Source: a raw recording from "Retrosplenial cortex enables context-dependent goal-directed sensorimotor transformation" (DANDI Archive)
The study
Thirsty head-fixed mice learn to lick for water within 1 s of a 3 ms deflection of one whisker, but only while one of two background noises plays (alternating every 20 trials); licking after a 10 ms tone is always rewarded. The authors image left dorsal cortex to ask how context affects activity between sensation and movement.

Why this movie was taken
One recording of many, not chosen for its content. Awake male mouse PB178 expresses the calcium indicator jRGECO1a (exact line inferred): brighter means more neuronal population calcium, though blood volume and movement also alter brightness. Widefield through the skull; no single cells. One dF/F panel, -6.1% (black) to +9.2% (white), relative to each pixel's 25th percentile; no haemodynamic, motion or bleaching correction. Anterior right, lateral up, midline along the bottom; top right corner is outside the brain. Pixels 27.8 µm (unclear whether before the 2x enlargement). 200 frames, 0-29.85 s, 0.15 s each (15 raw frames averaged). Brown noise: whisker rewarded. Whisker 2.9 s (lick ~3.3 s, water); tone 10.6 s (lick ~11.4 s, water); no-stimulus trial 18.0 s (no lick response); whisker 26.2 s (lick ~26.7 s, water). Other movements are unlisted.

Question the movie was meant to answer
Does cortical brightness change around whisker, tone and no-stimulus trials and licking, and if so where and when?

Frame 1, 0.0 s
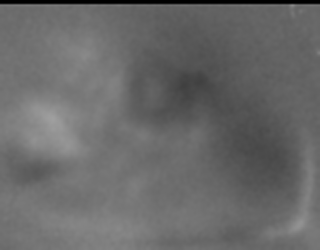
The left dorsal cortex of this awake mouse is a sheet of linked areas: visual cortex at the back, whisker, limb and mouth somatosensory areas more laterally, motor areas in front, and retrosplenial cortex beside the posterior midline. From other work, a whisker deflection reaches barrel cortex through brainstem and thalamus within tens of milliseconds, then engages secondary somatosensory and whisker motor cortex. Licking recruits anterolateral motor and mouth areas. When neurons fire, calcium entry brightens jRGECO1a, so each region reports pooled activity, including that of dendrites and axons. At 0.15 s per frame, the first steps of this relay will largely blur together. Brown noise currently makes the whisker rewarded, so the test is how brief touch or sound leads to licking and how this differs from a no-stimulus trial.

Now, 2.9 s before the first whisker stimulus, the cortex is already unevenly active. A posterior patch, probably visual cortex, is moderately above its low reference level, while central-lateral, probably somatosensory, and frontal, probably motor, territories sit near or slightly below theirs. This suggests spontaneous activity without strong sensorimotor drive, although uncorrected blood volume could contribute. The thin bright curve at the anterior margin is more likely a vessel or tissue edge than an active area.

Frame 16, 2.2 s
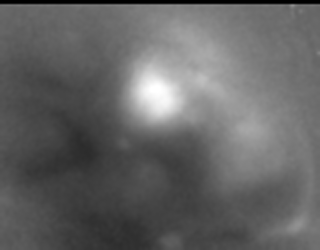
The somatosensory cortex generates strong bursts of its own before any trial cue: the whisker will not be deflected for another 0.7 s. Central-lateral and frontal cortex first fall to 4-5% below reference at 0.45 s, then the central-lateral population rebounds to about 7% above it at 0.6 s and fades by 1.0 s. Activity next occupies an oblique lateral-to-frontal band, probably tongue/jaw somatosensory and motor cortex, at 1.2-1.4 s. At 2.2 s the same central-lateral population bursts again, rising about 10% in a single 0.15 s step. Rises this focal and rapid fit synchronous firing and calcium entry better than slower blood-volume change. The site lies between the approximate positions of whisker and tongue/jaw somatosensory cortex, so it is probably anterior barrel, nose or mouth cortex.

Self-initiated whisking or face movement could drive this through touch and muscle feedback, but a spontaneous cortical event is also possible. The anterior margin's bright line shifts between segments, consistent with tissue motion and supporting its reading as a vessel or edge. Posterior and medial cortex meanwhile dims, through lower activity or increased blood absorption.

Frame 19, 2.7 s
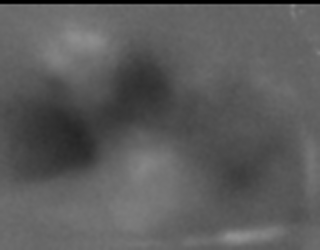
The spontaneous burst in somatosensory cortex has ended before the whisker stimulus. Its population calcium falls by about 40% by 2.4 s, is back near reference by 2.5 s, and is about 3% below it by 2.7 s. A drop this fast suggests that most of the neurons stopped firing together, leaving pumps and buffers to clear their calcium. The undershoot could reflect inhibition and adaptation after the burst, or increased blood volume absorbing light.

As the focus fades, a more medial population, probably limb/trunk somatosensory or adjoining motor cortex, brightens to a weaker peak at 2.5 s, then spreads medially and dims. A posterolateral patch, near the approximate position of auditory cortex, appears at 2.5 s and persists. Probable visual cortex instead stays about 3% below reference, its low sharply bordered, so neighbouring areas move in opposite directions. Activity may be passing between connected areas, or successive body movements may be recruiting them; the shifting bright line at the margin fits continued brain movement.

The whisker stimulus will probably meet a sensorimotor cortex that is quiet or suppressed in places.

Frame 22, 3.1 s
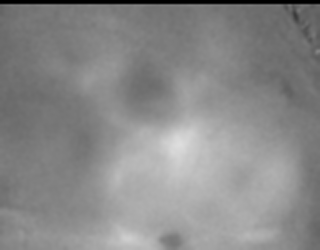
The whisker stimulus appears in whisker somatosensory cortex first, then frontal and medial cortex is recruited, from the quiet state the last note predicted. At 2.9 s, as the whisker is deflected, probable barrel cortex is still about 3% below reference, with only faint frontal brightening. By 3.0 s it has risen about 4%, more than its surroundings, while probable secondary whisker cortex rises less and keeps climbing. In a related delayed-licking task, deflecting one whisker first excited focal primary and secondary whisker areas (PMC8285666), so this is probably the touch response, partly hidden because it starts from a low. The suppressed central-lateral patch just anterior to it recovers only to about reference.

By 3.1 s calcium surges across frontal-medial territory, probably motor and limb somatosensory cortex. The first detected lick comes at about 3.3 s, so this spread probably includes conversion of touch into action, with arousal and early jaw or body movement mixed in. Fine dark lines and a dark spot appear at the margins with this surge but not with the earlier touch rise, so brain movement may exaggerate the surge only. With one trial, a coincident spontaneous wave remains possible.

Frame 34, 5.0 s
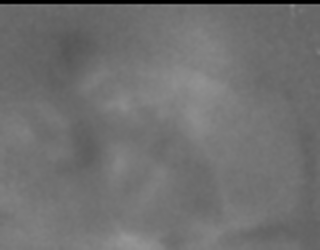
The mouse's response to the whisker stimulus now becomes a sustained sensorimotor state that lasts through early licking, then shuts down. From 3.3 s, around the first detected lick, a second population brightens anterolaterally, probably tongue/jaw somatosensory and motor cortex, peaking near 3.5 s. The earlier anteromedial focus intensifies and extends posteromedially, staying near its peak from 3.3 to 3.8 s. Tongue and jaw movement, water contact, limb movement and reward-related arousal could all sustain this firing, so it is no longer a purely tactile response. Probable barrel cortex, only modestly raised, declines over this period, and visual cortex, about 3% up at 3.3 s, falls back to reference by 3.6 s.

Activity fades unevenly: the two frontal foci weaken after 4.2 s, while a posterolateral strip near secondary whisker cortex and a posteromedial patch outlast them until about 4.7 s. By 5.0 s most cortex is near reference, suggesting that firing has fallen and calcium has been cleared, although rising blood volume could deepen the drop. The anterior dark lines fade between 4.1 and 4.3 s, suggesting the brain settles as activity falls, so movement probably contributed to both.

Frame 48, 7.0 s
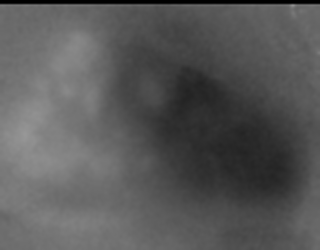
The cortex has left the lick-related state and, with no task stimulus in this interval, is fluctuating on its own between local bursts and widespread quiet. Small foci spanning probable whisker and mouth somatosensory cortex at 5.3 s give way by 5.7 s to one compact, moderate central-lateral burst, at the site between these areas that burst before the first trial. A dimmer ring surrounds it, as if neighbouring populations were quieter.

Frontal-medial cortex falls well below reference by 6.0 s and recovers into a weak band spanning lateral somatosensory to frontal cortex at 6.6 s. At 6.8 s the weaker activity is split between a focus nearer probable barrel cortex and a medial limb or motor patch. By 7.0 s probable motor and limb areas have plunged to their deepest low of the interval, while posterior, probably visual, cortex brightens.

Falling and recovering within fractions of a second favours synchronized loss of firing over slower blood-volume change, though blood or movement may deepen the dips. Probably the mouse has entered quieter wakefulness, where slow, roughly 1 Hz fluctuations are known from other work; unrecorded movements could also drive the bursts.

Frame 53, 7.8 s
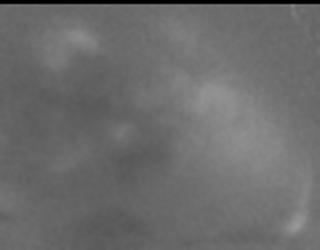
The cortex climbs out of its frontal low area by area, still with no task stimulus, so this recovery is internally generated or tied to unrecorded movement. The central-lateral population between probable barrel and mouth cortex leads with a compact burst at 7.2 s while probable limb and motor cortex around it stays suppressed. It is the same site that burst at 5.7 s. The burst is gone, and the patch below reference, by 7.4 s. Such a drop is possible for this indicator without an optical change: in Thy1-jRGECO1a mice its half-decay was about 110-180 ms, against about 390 ms with viral expression (PMC6181368). It implies that firing stopped almost at once, though falling background activity may add to it.

Medial territory recovers first, and the central-lateral low lasts longest. By 7.8 s a broad, modest rise spans somatosensory to frontal motor cortex, while posterior, probably visual, cortex has dimmed, reversing the earlier front-back contrast. A small posterolateral focus near probable auditory cortex appears at 7.7 s and persists.

The anterior margin's bright edge returns from 7.5 s, suggesting renewed brain movement, so quiet wakefulness is less certain than I proposed.

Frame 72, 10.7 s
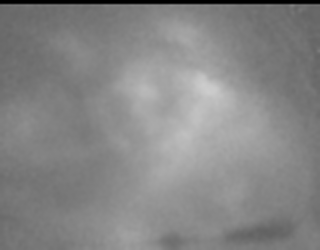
Visual cortex goes through a burst and a long low before the tone, then much of the dorsal cortex activates together. Its probable territory brightens at 8.2 s, darkens by 8.7 s and is deeply below reference at 9.3 s. The low then shrinks to a sharp-edged patch at 9.8 s and is mostly gone by 10.2 s. Synchronized silence after the burst could explain this, but a low lasting over a second also suits a delayed rise in absorbing blood. The central-lateral population separately drops at 8.7 s while its neighbours stay active.

By 9.8 s probable somatosensory-motor cortex rises, then partly fades. At 10.7 s, just after the tone, it surges, strongest in a band from anterolateral cortex toward the midline, and visual cortex joins weakly. Licking comes about 0.7 s later, so detected licks cannot drive this. Sound-evoked arousal or body movement is plausible, but the rise may have begun before the tone. Returning dark lines at the margins indicate brain movement, which could inflate it.

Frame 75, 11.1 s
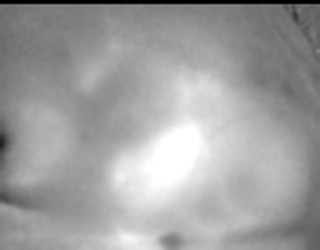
The tone is now followed by strong recruitment of medial sensorimotor cortex, all before the first detected lick at about 11.4 s. By 10.8 s calcium has risen across frontal and medial cortex in a single step. The peak then moves from the anterolateral band to a medial population, probably limb somatosensory and adjoining motor cortex, which exceeds the display's +9.2% ceiling from 10.9 s and over a wider area by 11.1 s.

Such a sustained, focal climb suggests continued firing as the mouse braces, moves its limbs or prepares to lick. Dark lines at the anterolateral margin sharpen by 10.8 s, in the same step, so the brain is probably already moving, and limb feedback may contribute. The whisker trial recruited similar frontal-medial territory, which favours a shared arousal or action component over a purely auditory one.

Visual cortex brightens to a peak near 10.9 s, then levels off, and an oblique posterolateral strip emerges, closer to secondary whisker cortex than to auditory cortex. Probable barrel cortex rises less than its surroundings, unlike after the whisker deflection, so it shows no local response to the tone.

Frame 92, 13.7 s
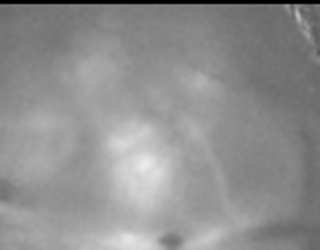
Licking begins, and the tone response passes from medial cortex into a broad frontal-anterolateral state. By 11.6 s, about 0.2 s after the first detected lick, the medial peak has dropped by roughly a quarter while a band toward anterolateral cortex, probably tongue/jaw and forelimb areas, brightens with frontal motor cortex. Tongue, jaw and water contact could drive this shift, as after the whisker-trial lick. Visual cortex drops sharply at about the first lick, as it did just after the first lick in the whisker trial.

The frontal state is brief: it weakens by 12.0 s and has halved by 12.3 s. Medial cortex, probably limb/trunk somatosensory, brightens again by 12.0 s and stays active, with another peak at 13.5 s as visual and probable barrel cortex also brighten. The whisker trial also left posteromedial activity last, but for less time, so limb or postural movement, perhaps with whisking, probably continues beyond the frontal response; slow calcium clearance alone would not make it rebrighten.

The anterolateral edge lines fade, then return bright from 13.2 s, suggesting the brain settles and shifts again. The posterolateral strip stands out first at 11.4 s and again near 12.0 s, so it follows licking or movement at least as closely as the tone.

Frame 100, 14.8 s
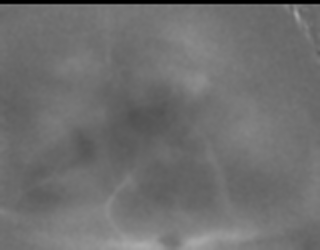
The activity that outlasted the tone response in medial cortex now winds down, and a low then spreads from posterior cortex forward. Medial cortex, probably limb/trunk somatosensory, is still strongly active at 13.8 s, with its brightest point shifted laterally, toward probable barrel cortex, which is itself raised to 4-5% until 13.9 s. No whisker stimulus was given, so self-generated whisking, limb or postural movement may drive this. The peak then falls by about a third by 14.1 s, as if that movement were ending. Anterolateral cortex, probably tongue/jaw or forelimb, brightens modestly to a peak near 14.4 s, so activity moves between areas before it subsides.

A small population beside visual cortex is already darker than its neighbours at 14.1 s. By 14.7 s posteromedial territory, probably medial visual and retrosplenial, is below reference while frontal cortex stays active; by 14.8 s central sensorimotor cortex has dropped too. This could be a travelling loss of firing as arousal falls. However, curved vessels now stand out brighter than surrounding tissue, so blood-volume change or a small brain shift may contribute. No task stimulus explains this sequence.

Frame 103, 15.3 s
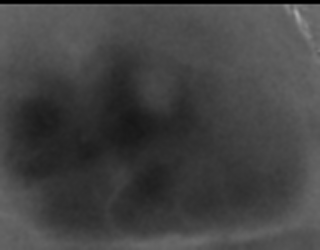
The cortex fires one local burst and then falls almost silent across its dorsal surface, with no task stimulus; the next trial is nearly 3 s away. At 15.0 s the central-lateral population between probable barrel and mouth cortex brightens strongly with a weaker medial patch, perhaps a connected limb or motor area, while visual and frontal-medial territories are already low. By 15.2 s the burst has nearly gone, and by 15.3 s the low spans most of the cortex, deepest in somatosensory and posterior areas. The burst site remains less dark than its neighbours, as expected if calcium is still clearing there.

The lows appear at both ends before the centre drops, so my idea of a simple back-to-front wave is weakened. Synchronized loss of firing in quiet wakefulness fits this speed, as around 7.0 s. The margins dim less and the anterior edge barely shifts, arguing against movement or a uniform light change, but increased blood absorption may deepen the low.

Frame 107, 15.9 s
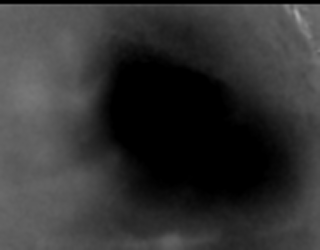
The sensorimotor cortex sinks into its deepest low so far while posterior cortex escapes it, with no task stimulus for another 2 s. The central-lateral burst site, less dark at 15.3 s, has joined the low by 15.5 s, supporting my view that its calcium was still clearing. Medial cortex briefly recovers then, but by 15.6 s nearly the whole dorsal surface plunges, with visual and somatosensory territories below the display's -6.1% floor. Posterior cortex rebounds within one frame, probable retrosplenial cortex most strongly, while the low persists centrally and by 15.9 s deepens into frontal-medial, probably limb and motor, cortex.

Populations probably stop and restart firing together, with each area following its own timing; the visual low's sharp border suggests an area boundary. Medial and posterior reversals every 0.15 s are too fast for blood volume alone and faster than the roughly 1 Hz rhythm I suggested, though this sampling cannot establish a frequency. The steady anterior edge argues against movement, but blood absorption may deepen the lasting central low.

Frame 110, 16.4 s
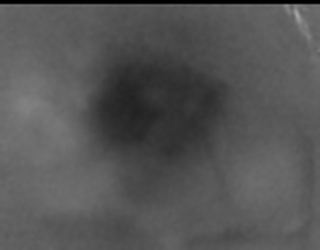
The sensorimotor cortex comes out of its deep low, again with no task stimulus. Frontal-medial cortex, probably limb and motor areas, was the last to go silent but recovers ahead of the central-lateral core. It lifts slightly by 16.1 s, then jumps to about reference between 16.2 and 16.4 s. So large a step in 0.15 s suggests neurons resuming firing together, and it weakens my idea that blood absorption held this low down, though blood may still contribute to what remains.

Probable whisker and neighbouring somatosensory cortex stays below reference, its low shrinking to a patch with a sharp anterolateral corner. The same order, medial first and central-lateral last, followed the 7.0 s low, so this population may have a longer silent phase or weaker restarting input.

A posteromedial population, perhaps retrosplenial or medial visual cortex, brightens modestly to a peak at 16.2 s, then fades as frontal cortex recovers. That order could reflect activity passing forward, but one sequence cannot show it. The anterior edge stays steady, arguing against large brain movement.

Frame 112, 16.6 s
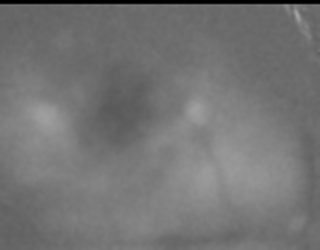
The sensorimotor cortex finishes leaving its low and enters a modest active phase, still over a second before the next trial, so internal activity or unrecorded movement must drive it. Frontal cortex, probably motor, leads: it climbs clearly above reference by 16.5 s, then largely levels off. Most of the central low lifts in the same step, and by 16.6 s a compact population just inside its former anterior border has gone from suppressed to locally brightest.

This rebound, within 0.3 s, fits neurons resuming firing together and further weakens blood absorption as the main cause of the low. The posterior part, probably whisker or neighbouring somatosensory cortex, recovers last, to just below reference, so I should not have treated the central low as one population.

A posterior focus, probably in visual cortex, brightens in parallel from 16.5 s, so activity need not be passing simply from back to front. The anterior edge remains steady, giving no sign of large brain movement.

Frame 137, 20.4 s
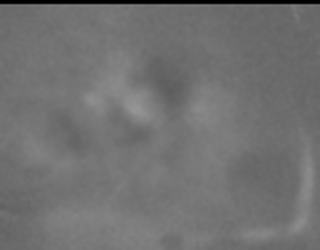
The sensorimotor cortex produces two strong bursts around the no-stimulus trial, neither tied to a task cue or a lick response. The compact population that rebounded at 16.6 s, close to the approximate position of tongue/jaw somatosensory cortex, becomes the peak of a broad burst by 17.2 s that spreads into central-lateral and frontal motor cortex. With no detected lick, jaw, face or forelimb movement could drive it. By 17.9 s, just before the trial, the central-lateral part is below reference while an anterolateral band stays active.

At 18.15 s, just after the trial begins, probable barrel and auditory cortex brighten briefly, though nothing was delivered. Foci in sensory cortex can therefore arise here without touch or sound, and this rise is smaller and less local than that after the first deflection. Small central foci and modest frontal activity follow at 18.6 s. The second burst builds from 19.2 s and peaks at 19.4-19.5 s in the same tongue/jaw territory, too late for a simple trial response. By 19.8 s that part is near reference while central-lateral cortex outlasts it, and by 20.4 s only patchy activity remains.

The intense medial focus seen after the tone is absent throughout. Bursts this strong without a cue make single-trial responses harder to attribute to the stimulus.

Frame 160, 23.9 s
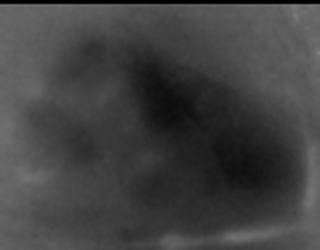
The cortex passes activity between its back, centre and front, then falls into another deep low, with no task cue to explain it. A compact central-lateral burst at 20.6 s is followed by visual activity from 20.9 s, while an oblique band, probably tongue/jaw somatosensory and motor cortex, drops below reference at 21.0-21.3 s. The central-lateral population bursts again at 21.4 s, and the once-suppressed band then peaks strongly at 21.9 s, pauses, and peaks again at 22.6-23.0 s. Visual cortex surges at 23.3 s as frontal cortex darkens. Front and back are thus opposed at times, but both are bright at 23.1 s, so the opposition is not strict and may follow changing internal state or face movement.

A third, strong central-lateral burst at 23.4 s vanishes within 0.15 s, and by 23.9 s both ends drop. The low is deepest along the tongue/jaw band and in frontal cortex, while posterior margins are spared. Synchronized silence suits that collapse better than blood alone, though delayed, activity-driven absorption could deepen it. A vessel turns from dark to bright between 22.2 and 23.3 s and the medial edge shifts, so brain movement probably contributes, unlike in the steadier low near 15.6 s.

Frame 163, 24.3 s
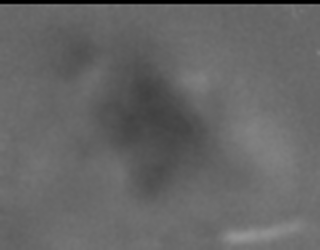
The cortex climbs out of its deep low in the order seen after the 15.6 s low, about 2 s before the next whisker stimulus, so no task cue can be driving it. Posteromedial cortex, probably retrosplenial, rises first at 24.0 s, while the central-lateral low still broadens posteriorly. Frontal cortex, probably motor, then jumps close to reference by 24.1 s and slightly above it by 24.3 s, joined by a small anterolateral focus. Central-lateral cortex, probably whisker and neighbouring somatosensory areas, is again last, its remaining low sharply bordered anterolaterally.

So abrupt a frontal step suggests neurons resuming firing together, which weakens the delayed blood absorption I offered in the last note, at least for frontal cortex. Repetition of this order suggests that restarting input reaches central-lateral cortex late, or that its silent phase lasts longer. The bright anterior edge disappears during the frontal jump, so the brain settling after movement may exaggerate that rise, though it cannot easily explain the opposite changes elsewhere at 24.0 s.

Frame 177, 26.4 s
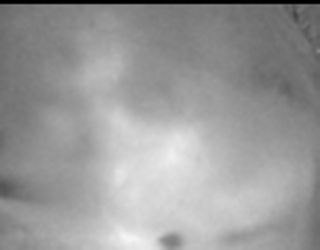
The mouse's second rewarded whisker trial excites probable barrel cortex first, then medial sensorimotor cortex, before the first detected lick at about 26.7 s. At 26.1 s, just before the deflection, central-lateral and anterolateral populations brighten on their own while visual cortex is low. At 26.25 s a compact focus in probable barrel cortex jumps nearly 5%, and probable secondary whisker cortex follows more slowly. This matches the place and delay seen after the first deflection and is more local, so a touch response is likely, although weaker foci also appeared in the no-stimulus trial. Tongue/jaw cortex falls as barrel cortex rises; such suppression follows whisker touch in a related task (PMC8285666), but here an earlier burst may simply be ending.

By 26.4 s calcium surges in probable limb somatosensory and motor areas, as after the first whisker stimulus and the tone, supporting a shared component of arousal, body movement or lick preparation. Dark margin lines return in this step, after the touch focus, so brain movement may inflate the surge.

Before the trial, sensorimotor cortex recovers by 24.6 s and falls low again, then visual cortex is strongly active at 25.6 s. A brief central-lateral rebound at 25.2 s, while frontal-medial cortex stays low, shows that central-lateral cortex does not always restart last, as I suggested.

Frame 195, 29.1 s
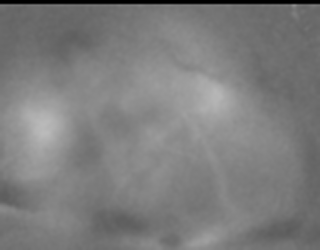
The second whisker response reaches its medial peak before licking, then contracts into medial cortex before ending. An oblique band through probable limb and motor cortex exceeds the display ceiling from 26.6 s; by 26.9 s, about 0.2 s after the first detected lick, frontal and anterolateral, probably tongue/jaw, areas have joined. Tongue and jaw movement, water contact and arousal could all drive this. Probable barrel cortex fades to well below its touch peak by 27.0 s, behind a sharp border, while visual cortex drops from about 5% to 1.5%, as around licking in both earlier rewarded trials.

Activity falls by 27.3 s, but medial cortex rebrightens strongly by 27.8 s and narrows posteromedially by 28.2 s. Slow calcium clearance cannot explain a second rise, so neurons probably fired again with limb or postural movement, as after the tone; persistent dark edge lines fit continued displacement.

At 28.5-28.8 s activity spreads to probable barrel cortex, as strongly as after the deflection but over 2 s later, so self-generated whisking or posture is more likely than touch, as in the late rise after the tone. Visual cortex brightens alongside it and outlasts it to 29.1 s, when a small anterolateral focus also persists.

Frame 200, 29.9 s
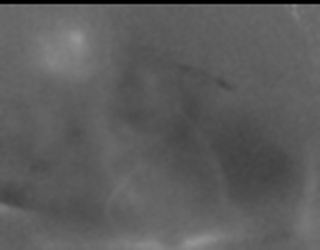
The sensorimotor cortex fires one last, modest burst, then drops into a broad but shallower low than at 15.6 s, about 3.5 s after the whisker stimulus. The anterolateral focus grows into a band, probably tongue/jaw, forelimb and neighbouring somatosensory cortex, by 29.4 s, then contracts toward frontal cortex at 29.6 s. Visual activity fades more gradually alongside it, so back and front need not alternate.

By 29.7 s the band is gone and frontal cortex, probably motor, has fallen below reference; by 29.9 s the low includes central and visual cortex. Neurons probably stopped firing together at the front first, unlike the posterior-first decline near 14.7 s, so these lows have no fixed direction. A posterolateral population near the approximate position of auditory cortex instead brightens at 29.7 s and remains the main active site. Similar foci there appeared at 7.7 and 24.6 s without any tone, so it need not report sound.

The anterolateral dark line sharpens and a faint anterior edge returns, so movement may exaggerate the frontal drop; increased blood absorption could deepen it.

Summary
The dorsal cortex links whisker, sound, movement and internal state through connected sensory and motor areas, and jRGECO1a reports their pooled calcium. In this thirsty mouse, strong internal or movement-related activity continued between trials: a central-lateral population, between probable barrel and mouth cortex, burst at 0.6 and 2.2 s, before any cue, and frontal-medial cortex fell low at 7.0 s. In the first frame after each whisker deflection (3.0 and 26.25 s) probable barrel cortex rose by 4-5%, with secondary whisker cortex close behind. All three rewarded trials then recruited frontal-medial, probably limb and motor, cortex before the first detected lick: whisker at 3.1 s, tone at 10.7-11.1 s, whisker at 26.4 s. Anterolateral, probably tongue/jaw and forelimb, cortex strengthened around licking (3.3-3.5, 11.6 and 26.9 s). Medial cortex stayed active or rebrightened afterwards, to 4.7, 13.9 and 28.8 s. The no-stimulus trial at 18.0 s brought no lick response, only brief sensory foci at 18.15 s and modest activity at 18.6 s, but strong uncued bursts peaked at 17.2 and 19.4 s. Broad lows, deepest at 15.6-16.0 s, probably reflect neurons falling silent together, with some contribution from blood and movement.

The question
Yes for where and when, only partly for why. After whisker deflection, brightness rises first in probable barrel cortex within one 0.15 s frame; these are the two largest local rises there in the clip, and the tone causes none. Similar early foci in primary and secondary whisker cortex are known from a related task (PMC8285666). Within about 0.2-0.5 s of whisker or tone, frontal-medial sensorimotor cortex brightens most strongly, before detected licking (3.1, 11.1 and 26.4 s), and activity broadens anterolaterally around licking. The no-stimulus trial lacks the intense medial focus. The brain's margins shift in the same step as each medial surge (3.1, 10.8 and 26.4 s) but not with the touch rises, so movement, arousal or lick preparation may drive or inflate the surges. Uncued bursts and uncorrected blood signals still limit attribution; a non-licking tdTomato mouse changed by only about 2% or less per frame. With four trials and only brown noise, the movie cannot address context.

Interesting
1. After the deep lows at 15.6 and 23.9 s, posteromedial cortex brightens first, then frontal cortex jumps within about 0.15 s, and central-lateral cortex recovers last. Restarting input may reach areas at different times. Confidence is low to moderate: a brief central-lateral rebound at 25.2 s breaks the order. Faster, haemodynamically corrected imaging with multi-site electrodes and pupil tracking could test it.

2. Medial cortex rebrightens after the lick-related peak at 12.0 and 27.8 s, and probable barrel cortex joins late (13.5-13.9 and 28.5-28.8 s), once on a tone trial. Slow calcium clearance cannot explain a second rise, so limb or postural movement, whisking or reward consumption may drive renewed firing. I am moderately sure it is renewed activity, unsure of its cause. Body and whisker video with rewarded and omitted water would separate these.

3. The central-lateral population bursts repeatedly without cues (0.6, 2.2, 5.7, 7.2, 15.0, 20.6, 21.4 and 23.4 s), yet the touch rise appears just posterior to it. It may represent the anterior whisker pad, nose or mouth, active during self-generated face movement. Confidence is moderate for the separation, low for the identity. Mapping single whiskers, nose and lip alongside face video would settle it.

